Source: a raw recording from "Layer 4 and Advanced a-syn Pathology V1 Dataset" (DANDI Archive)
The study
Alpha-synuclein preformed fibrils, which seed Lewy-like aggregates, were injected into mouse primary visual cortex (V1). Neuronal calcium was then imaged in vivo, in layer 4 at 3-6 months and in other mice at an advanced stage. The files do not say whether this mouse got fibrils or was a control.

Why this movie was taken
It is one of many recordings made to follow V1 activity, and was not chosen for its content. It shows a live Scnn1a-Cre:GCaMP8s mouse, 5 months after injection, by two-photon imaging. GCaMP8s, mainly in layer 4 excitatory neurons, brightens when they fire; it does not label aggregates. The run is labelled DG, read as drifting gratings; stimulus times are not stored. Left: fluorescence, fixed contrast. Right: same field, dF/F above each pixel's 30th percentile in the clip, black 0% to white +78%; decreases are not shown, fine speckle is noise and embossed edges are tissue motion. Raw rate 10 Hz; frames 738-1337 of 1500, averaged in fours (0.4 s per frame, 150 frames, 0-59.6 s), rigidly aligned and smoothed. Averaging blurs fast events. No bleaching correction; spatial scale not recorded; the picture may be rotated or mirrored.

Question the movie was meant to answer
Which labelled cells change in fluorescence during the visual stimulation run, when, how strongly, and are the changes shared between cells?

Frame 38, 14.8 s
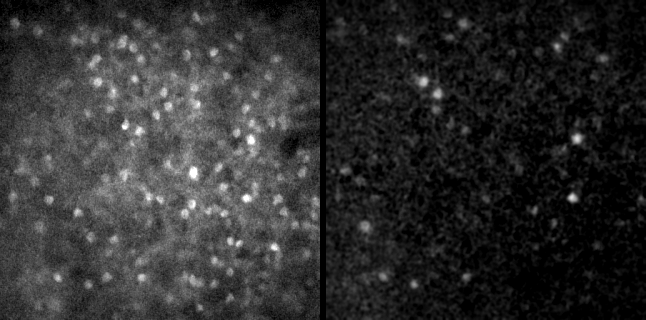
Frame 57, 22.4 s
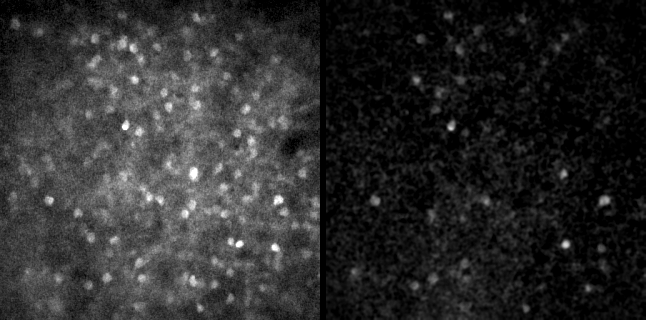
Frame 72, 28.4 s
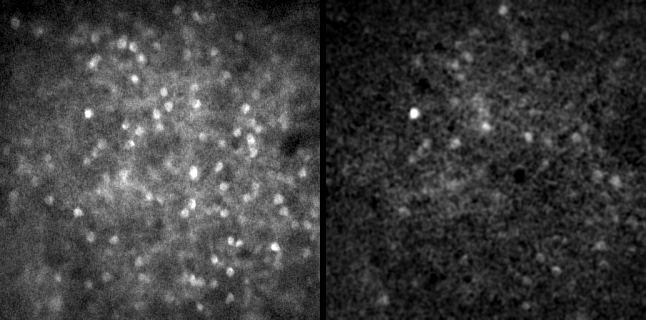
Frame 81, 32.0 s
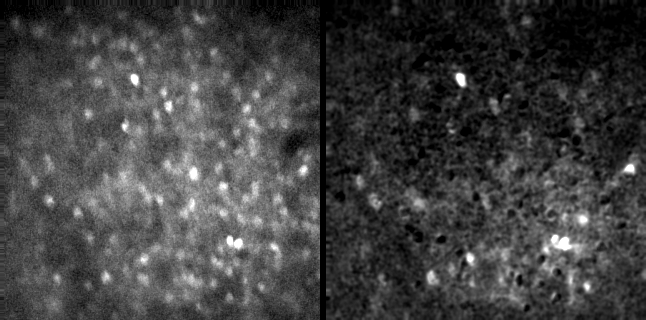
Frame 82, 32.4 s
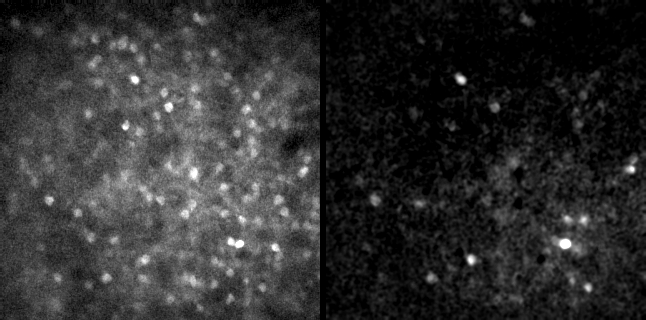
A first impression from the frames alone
A possible second, opposed group: the central soma and upper pair are raised in lulls and dark during bouts of the recurring group. The notes treat these cells separately, but the sheets suggest they go together. The small soma firing alone at 22.0-25.2 s sits at the position of one pair member. A pair member and the central soma are both raised at 11.6, 23.6 (faint), 37.2, 47.6, 50.8 and 56.0 s, mostly when the recurring group is off. When that group is active, pair positions become dark holes in the haze (about 16.8, 18.4, 28.4-30.4, 40.8-42.4 s). The central soma is a hole at 28.4 and 57.6 s. The switch is quick: raised at 37.2 and 56.0 s, dark by about 38.8 s (pair) and 57.6 s (central soma). Competing ensembles linked through inhibition, or opposite grating preferences, could do this. The dull alternative is that bright cells with a high 30th-percentile floor always look dark in haze, and decreases are hidden.

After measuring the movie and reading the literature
Two bright neurons quiet when a group fires
In one minute of recording from mouse visual cortex, two bright neurons were quieter than usual in all five bursts of a recurring group, but they were also quiet at other times, and the third neuron named did not clearly join them.

What cannot be tested comes first. Stimulus times, behaviour and injection status are missing, so no cause can be shown here. On the stricter null, the opposition also falls short once the search over all cells is allowed for (p=0.08 for P1, 0.075 for the central soma).

The first reader proposed that a central soma and a pair of neurons form a group opposed to a recurring one. I converted the left panel back to fluorescence, extracted 237 cell positions and removed local neuropil. The recurring group has five bouts, two of them cut by the excerpt.

Two of the three named cells do tend to be quiet in bouts. P1 is below its lull median in 5 of 5 bouts, which only 1 of 21 matched controls matches; the central soma also in 5 of 5, matched by 2 of 36 bright cells. P1 correlates with the group at -0.49, the lowest of 237 cells, and at a shift-corrected p of 0.007. P2 is weak: r=-0.24, p=0.10, and 1 of 5 bouts below its lull 30th percentile. The central soma is clipped on the left in 81% of its pixel-frames, and its unsaturated rim gives only -0.26.

Several measurements go against a true opponent group. P1 is quiet in almost as many frames outside bouts (32) as inside (35), and was already low 6 s before the 40 s bout. It is active inside the first bout. Its bout level, 98, equals a quiet stretch without a bout, 97. The twelve most opposed cells are not specially coherent (p=0.18, or 0.43 with the group removed). Some frames on the reader's list do not fit: P1 is dark at 38.8 s while the group is still low. One measurement favours suppression: P1 falls quickly near three later bouts, but the comparison windows were hand-chosen and it falls as fast inside bout one.

Processing could contribute. The 30th-percentile baseline makes any cell dark in about 30% of frames, decreases are hidden, and the excerpt leaves five bouts. Averaging in fours cannot create slow alternation, and motion, neuropil and haze do not track the group.

Opposed pairs exceed an independent-shift null in four of five other movies, including one spontaneous run. The likeliest reading, an inference, is that P1 and the central soma follow another stimulus or state.

No source paper was found. The nearest paper opened, PMC11015011, reports neurons inactivated during ensemble events in layer 2/3. Only the layer and preparation are left as new.

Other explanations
1. Chance overlap of slow traces, in cells picked because they looked dark: about 18%. For: five bouts; search-corrected p=0.08 (P1) and 0.075 (C) by phase randomisation; first third only -0.23 and -0.22. Against: shift-corrected p=0.007; bout counts beat most matched controls.
2. Active suppression by the group (competing ensemble): about 14%. For: P1 falls at or within 1.2 s before 3 of 4 later bouts (15.2, 26.4, 56.4 s), with rough decay times of 0.4-1.0 s, against 4-9 s in three lull windows. Against: those lull windows were hand-chosen and do not end at the floor, so the comparison is biased; P1 falls as fast (0.3 s) inside bout 1; it was already low 6 s before the 40 s bout; it never goes below its lull floor (minimum 78 on, 76 off). An indicator floor could hide suppression.
3. Display effect: about 3% as the whole reason for P1; a main reason for P2's holes. By construction about 30% of any cell's frames lie below its 30th percentile. In haze C, P1 and P2 are dark in 29-36% of frames, within the 10th-90th percentile range of bright cells (11-36%), but the on-bout excess of P1 is not shared (62 v 8%) and haze does not track G (r=-0.18).
4. Motion or focus: unlikely; shift 0.5 px or less; sharpness correlates with both G (0.21) and P1 (0.26).

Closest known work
Nearest: PMC11015011 (opened, passages read). Awake mouse V1 layer 2/3, drifting gratings, 12 mice: each ensemble event has co-active neurons (onsemble) and specifically inactivated ones (offsemble, larger in number), with faster calcium decay during the preferred stimulus. Same: neurons quiet when a group fires. Differs: here two cells in one clip, mainly layer 4, no stimulus times, mouse possibly fibril-injected. What is left as new is only the layer and the preparation.
PMC10774145 (opened, abstract and introduction passages): photoactivated V1 ensembles suppress cells beyond 30 µm; a mechanism for rival 2, by optogenetics.
PMC8643497 (opened, passages read): fibril-seeded mice, layer 2/3 of somatosensory cortex, more activity and more synchrony during whisking; the retrieved passages report no opposed groups.
PMC8376248 (not opened, abstract): stable V1 ensembles.
PMC5095518 (not opened, abstract): model with competitive groups through mutual inhibition.

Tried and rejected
Stimulus rhythm from pattern change and onset counts: no clean period. Motion and haze as drivers: not supported. A coherent second ensemble: the 12 most opposed active cells are no more correlated with each other than sets chosen the same way against shifted G (mean r 0.21, p=0.18; with G removed 0.11, p=0.43), although their average opposition exceeds the shift null. P1's best partner is (160,200), r=0.71; P2 ranks 17th for P1 and 12th for C. Alternative central soma (192,204): follows the group (r=+0.40), so not the one meant. Falls of P1 were fitted roughly on hand-chosen windows; inconclusive. Not possible: 1500 raw frames, stimulus alignment, darkness runs.

